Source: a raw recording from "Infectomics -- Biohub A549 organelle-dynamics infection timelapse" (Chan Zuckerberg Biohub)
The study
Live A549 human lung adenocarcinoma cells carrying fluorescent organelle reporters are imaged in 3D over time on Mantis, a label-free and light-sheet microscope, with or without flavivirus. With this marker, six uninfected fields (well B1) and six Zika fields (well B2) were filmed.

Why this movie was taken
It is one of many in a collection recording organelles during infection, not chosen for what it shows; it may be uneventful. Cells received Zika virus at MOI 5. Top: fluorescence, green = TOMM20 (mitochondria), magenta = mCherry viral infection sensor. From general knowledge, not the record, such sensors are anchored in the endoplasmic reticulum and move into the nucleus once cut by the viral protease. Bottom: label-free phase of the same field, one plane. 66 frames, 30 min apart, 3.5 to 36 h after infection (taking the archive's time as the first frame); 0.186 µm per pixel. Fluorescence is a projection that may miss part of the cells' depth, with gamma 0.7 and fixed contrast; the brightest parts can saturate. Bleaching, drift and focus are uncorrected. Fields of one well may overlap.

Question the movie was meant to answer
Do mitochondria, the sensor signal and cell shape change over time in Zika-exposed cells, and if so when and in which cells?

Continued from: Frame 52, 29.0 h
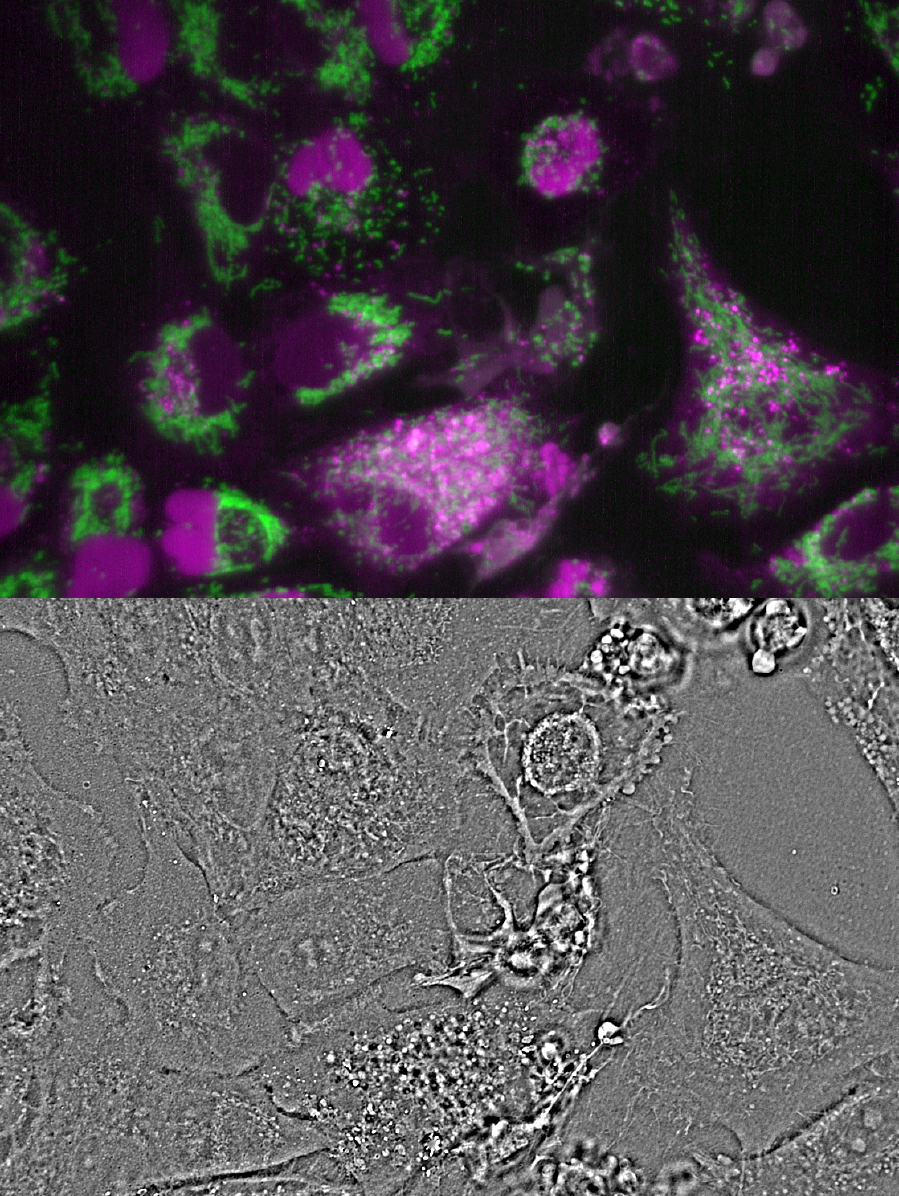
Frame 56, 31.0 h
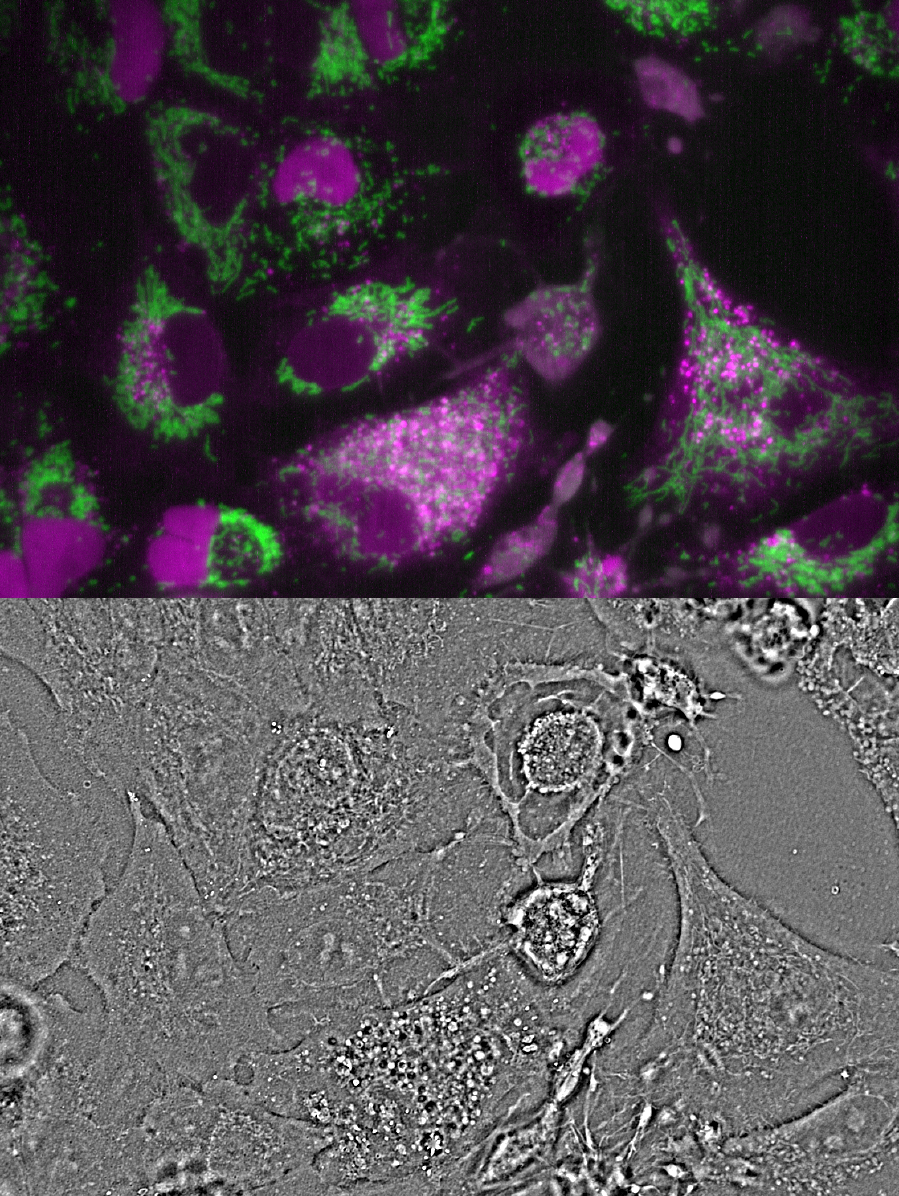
The wave of death pauses: no further cell in view clearly collapses, and the dying cells condense. By 29.5 h the round cell's remnant draws its blebs into a compact, tethered body with diffuse mCherry and TOMM20 specks, while the inner daughter's remnant becomes a beaded strand. Retained mCherry suggests their membranes have not fully ruptured. The bright fragments against the granule-packed cell are gone by 29.5 h, so overlap or loose attachment now seems likelier than uptake.

The elongated top cell stays rounded within its retraction fibres, but keeps a bright nucleus and does not bleb. More than two hours without division further weakens mitosis.

In the bright crescent cell, the mitochondrial shortening seen since about 23.5 h becomes extreme: short, scattered pieces surround a kidney-shaped nucleus, while the dim neighbours keep dense, longer networks. Fission from infection or stress is probable. The lower-left rings persist, so this architecture does not mean imminent death.

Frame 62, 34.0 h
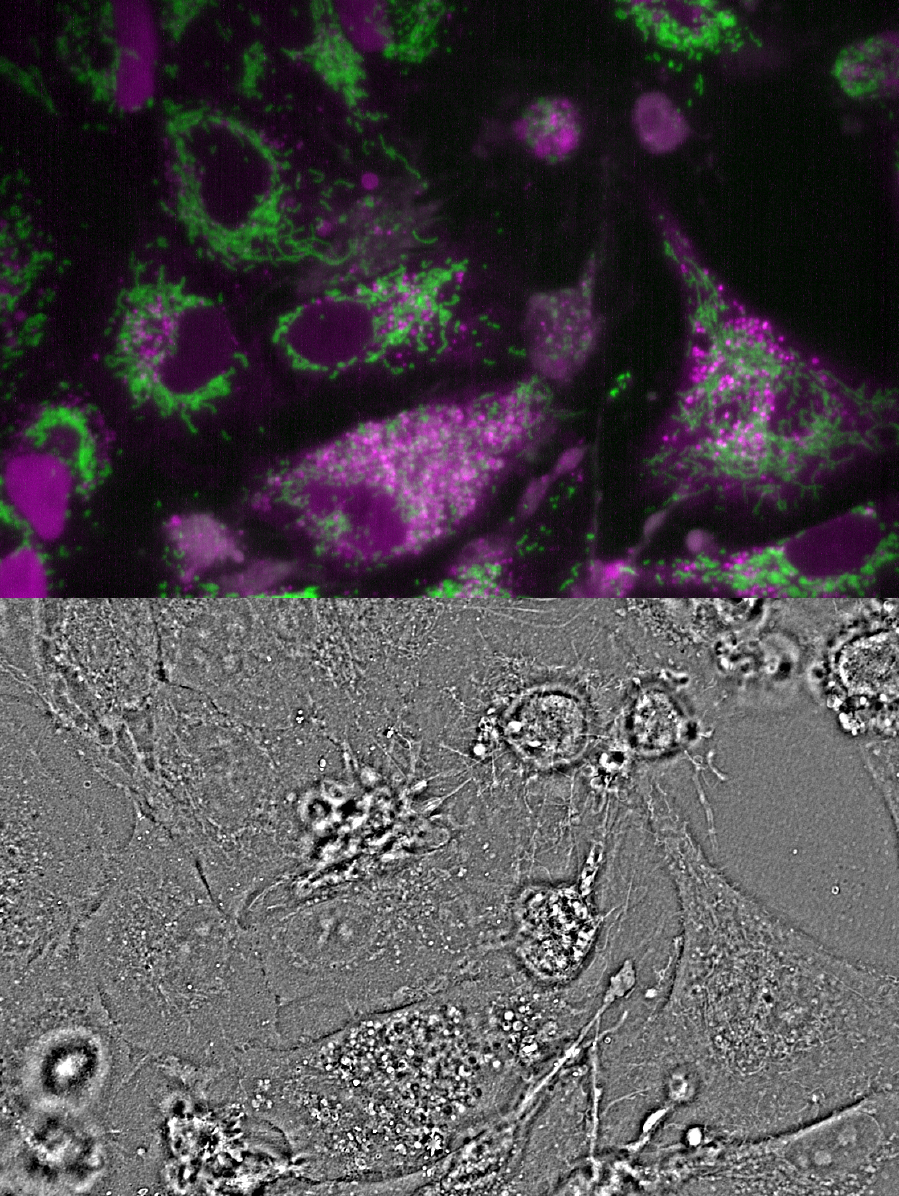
Death resumes, mostly taking cells with bright nuclear mCherry. The lower-left cell with the cleft nucleus keeps its mitochondrial ring until 32.0 h, then collapses by 32.5 h into a blebbed remnant with diffuse mCherry and one bright ball. By 33.0 h the crescent cell follows: its kidney-shaped nucleus gives way to small mCherry spheres, probably nuclear fragments or blebs, and the mCherry then fades, suggesting leakage. The elongated top cell, rounded for hours, balloons at 33.0 h and shrinks to a mottled body, confirming that it was dying rather than dividing. At the upper right, across the bare gap, a cell blebs at 33.5 h and rounds by 34.0 h although no bright nucleus was evident in the part in view.

These collapses still resemble apoptosis. The crescent cell's mitochondria were fragmented beforehand, whereas the lower-left ring stayed dense, so visible fragmentation is not a required prelude. The ring lasted about seven hours, so it marks a long pre-death state at most.

The dim cells survive. One beside the crescent cell's remnant surrounds its nucleus with TOMM20 and sends long tubules toward the vacated ground. Another bright lower-left cell also survives, its ring opening to an arc.

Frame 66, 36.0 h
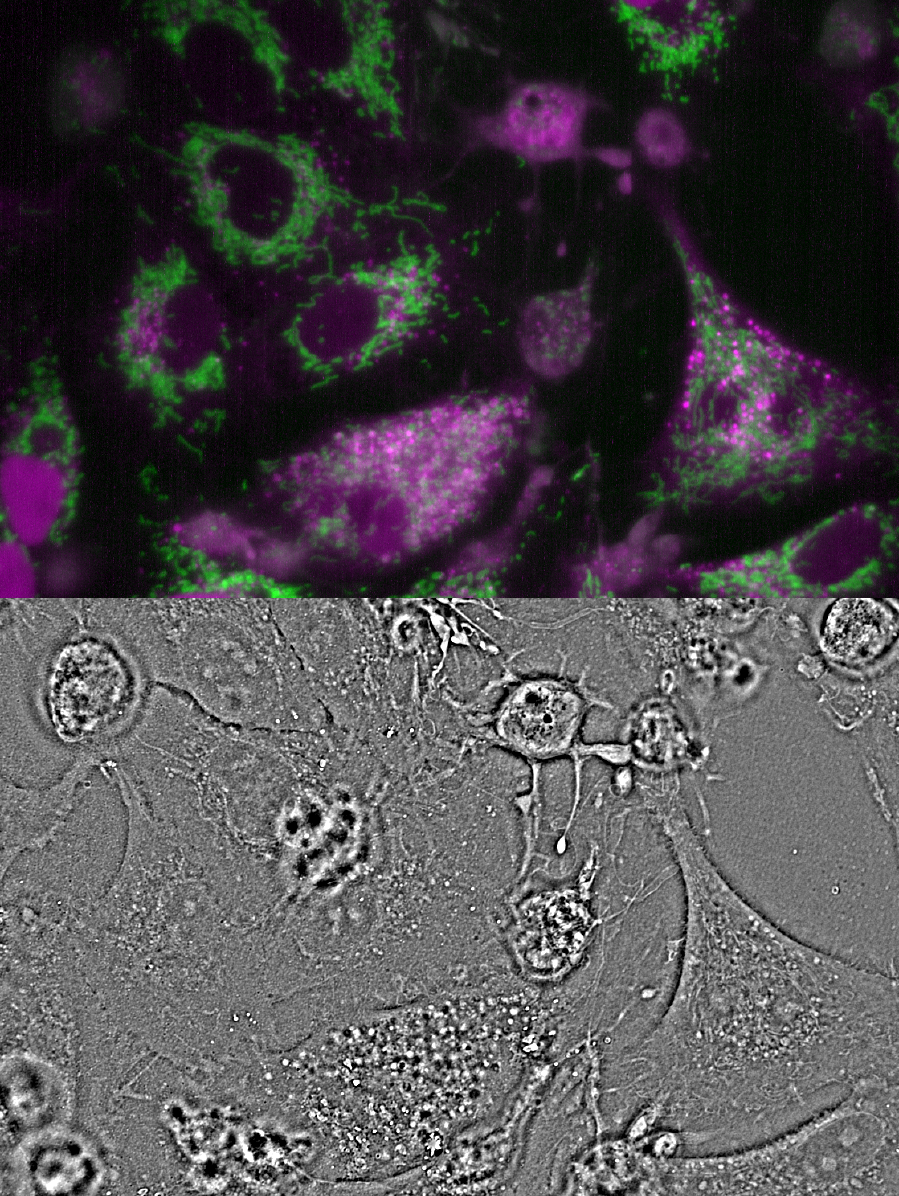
The cell losses continue through the last frames, and again bright nuclear mCherry precedes collapse. At the top edge one bright nucleus is gone by 34.5 h, leaving a blebbed mass. At the upper left, a bright elongated nucleus persists to 34.5 h, but by 35.0 h the cell rounds up with only faint mCherry and little TOMM20, so the transition takes less than an hour. The crescent cell's remnant loses nearly all mCherry as it condenses, probably through membrane leakage. The elongated top cell's remnant instead retains diffuse mCherry, loses its TOMM20 specks and hangs on beaded tethers.

Dim cells keep spread bodies and dense mitochondria, and one sends long tubules into the crescent cell's vacated ground. The granule-packed cell also survives, so its early brightness did not mark infection or decline. One bright lower-left cell still has mitochondria around a small pocket. Overall, the sensor rises cell by cell from about 12 h and deaths follow from 22 h. Three fields from the uninfected well, imaged over the same hours, show neither a build-up of bright nuclei nor waves of blebbing, so Zika is the likely cause, though each condition is a single well and no viral antigen is seen.

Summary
Zika makes its proteins at the endoplasmic reticulum, and the sensor should send mCherry into the nucleus once the viral protease cuts it. Until about 11 h these A549 cells crawl, repolarise and carry tubular TOMM20 networks with them, with no convincing nuclear rise. From about 12 h nuclear mCherry rises cell by cell: first the crescent, lower-edge and elongated top cells, from about 14 h the round cell and the migrating cell, while neighbours stay dim. Cells still divide between about 16 and 21.5 h, both the bright migrating cell and the round cell's dim neighbour at the free edge. From about 21.5 h several bright cells show a pocket framed by mitochondria beside the nucleus, often indented, probably the replication region that Zika gathers around the centrosome (PMC8699624, PMC13288479). From 22 h cells contract, bleb and lose organised TOMM20, resembling apoptosis, with clusters of deaths at 27.5–29 h and 32–35 h. Most followed bright nuclei; the first followed only a modest rise, and those at 26 and 33.5 h had no bright nucleus evident. At 36 h the binucleate cell and other dim cells remain spread with organised mitochondria, and the granule-packed cell also survives.

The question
Yes for all three readouts, in different cells at different times. Nuclear mCherry rises from about 12 h in the crescent and elongated top cells and later in others (compare 8.5 and 19 h), while the binucleate cell and the free-edge cell stay dim. Mitochondria form rings or arcs around pockets in some bright cells (27 h), shorten in the crescent cell from about 23.5 h until nearly all are small pieces by 30 h, and are lost at collapse; the binucleate cell keeps long tubules. Cell shape follows migration and division first, then rounding and blebbing from 22 h (27 and 36 h). Three fields from the uninfected well show no such build-up of bright nuclei (at most two at once, against up to eight here) and almost no blebbed remnants, and two other Zika fields repeat both changes. Infection is therefore the likely cause, but there is one well per condition, fields may overlap, no viral antigen is seen, and baseline nuclear mCherry differs between cells.

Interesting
1. The migrating cell's nucleus was already brightening for about two hours before it divided, and its daughters die within about an hour of each other (27.5 and 28.5 h), some ten hours after division and in different places. They may inherit the same infection stage. Confidence is low, because other cells died then too. Compare death intervals of sisters and unrelated bright neighbours across fields.

2. The pocket beside the nucleus can precede death by hours. One mitochondrial ring lasted about seven, a bright cell keeps one at 36 h, and the round cell's clear pocket grew about fourfold, to 40 µm², in the three hours to 26.5 h and the cell collapsed by 27.5 h. It could be a replication compartment or, for the clear one, a vacuole. I am moderately sure of the architecture, less of its cause. Stain for dsRNA, NS3, an ER marker and a centrosome marker, with protease or replication inhibitors.

3. Dim cells survive despite MOI 5, and the free-edge cell's daughters stay dim after division. They may have escaped infection, restricted it through interferon, which strongly limits Zika in A549 cells (PMC7290589), or carry little sensor. The survival is clear here, the reason unknown. Stain the same field for viral antigen, interferon-response proteins and total sensor, and repeat with interferon signalling blocked.

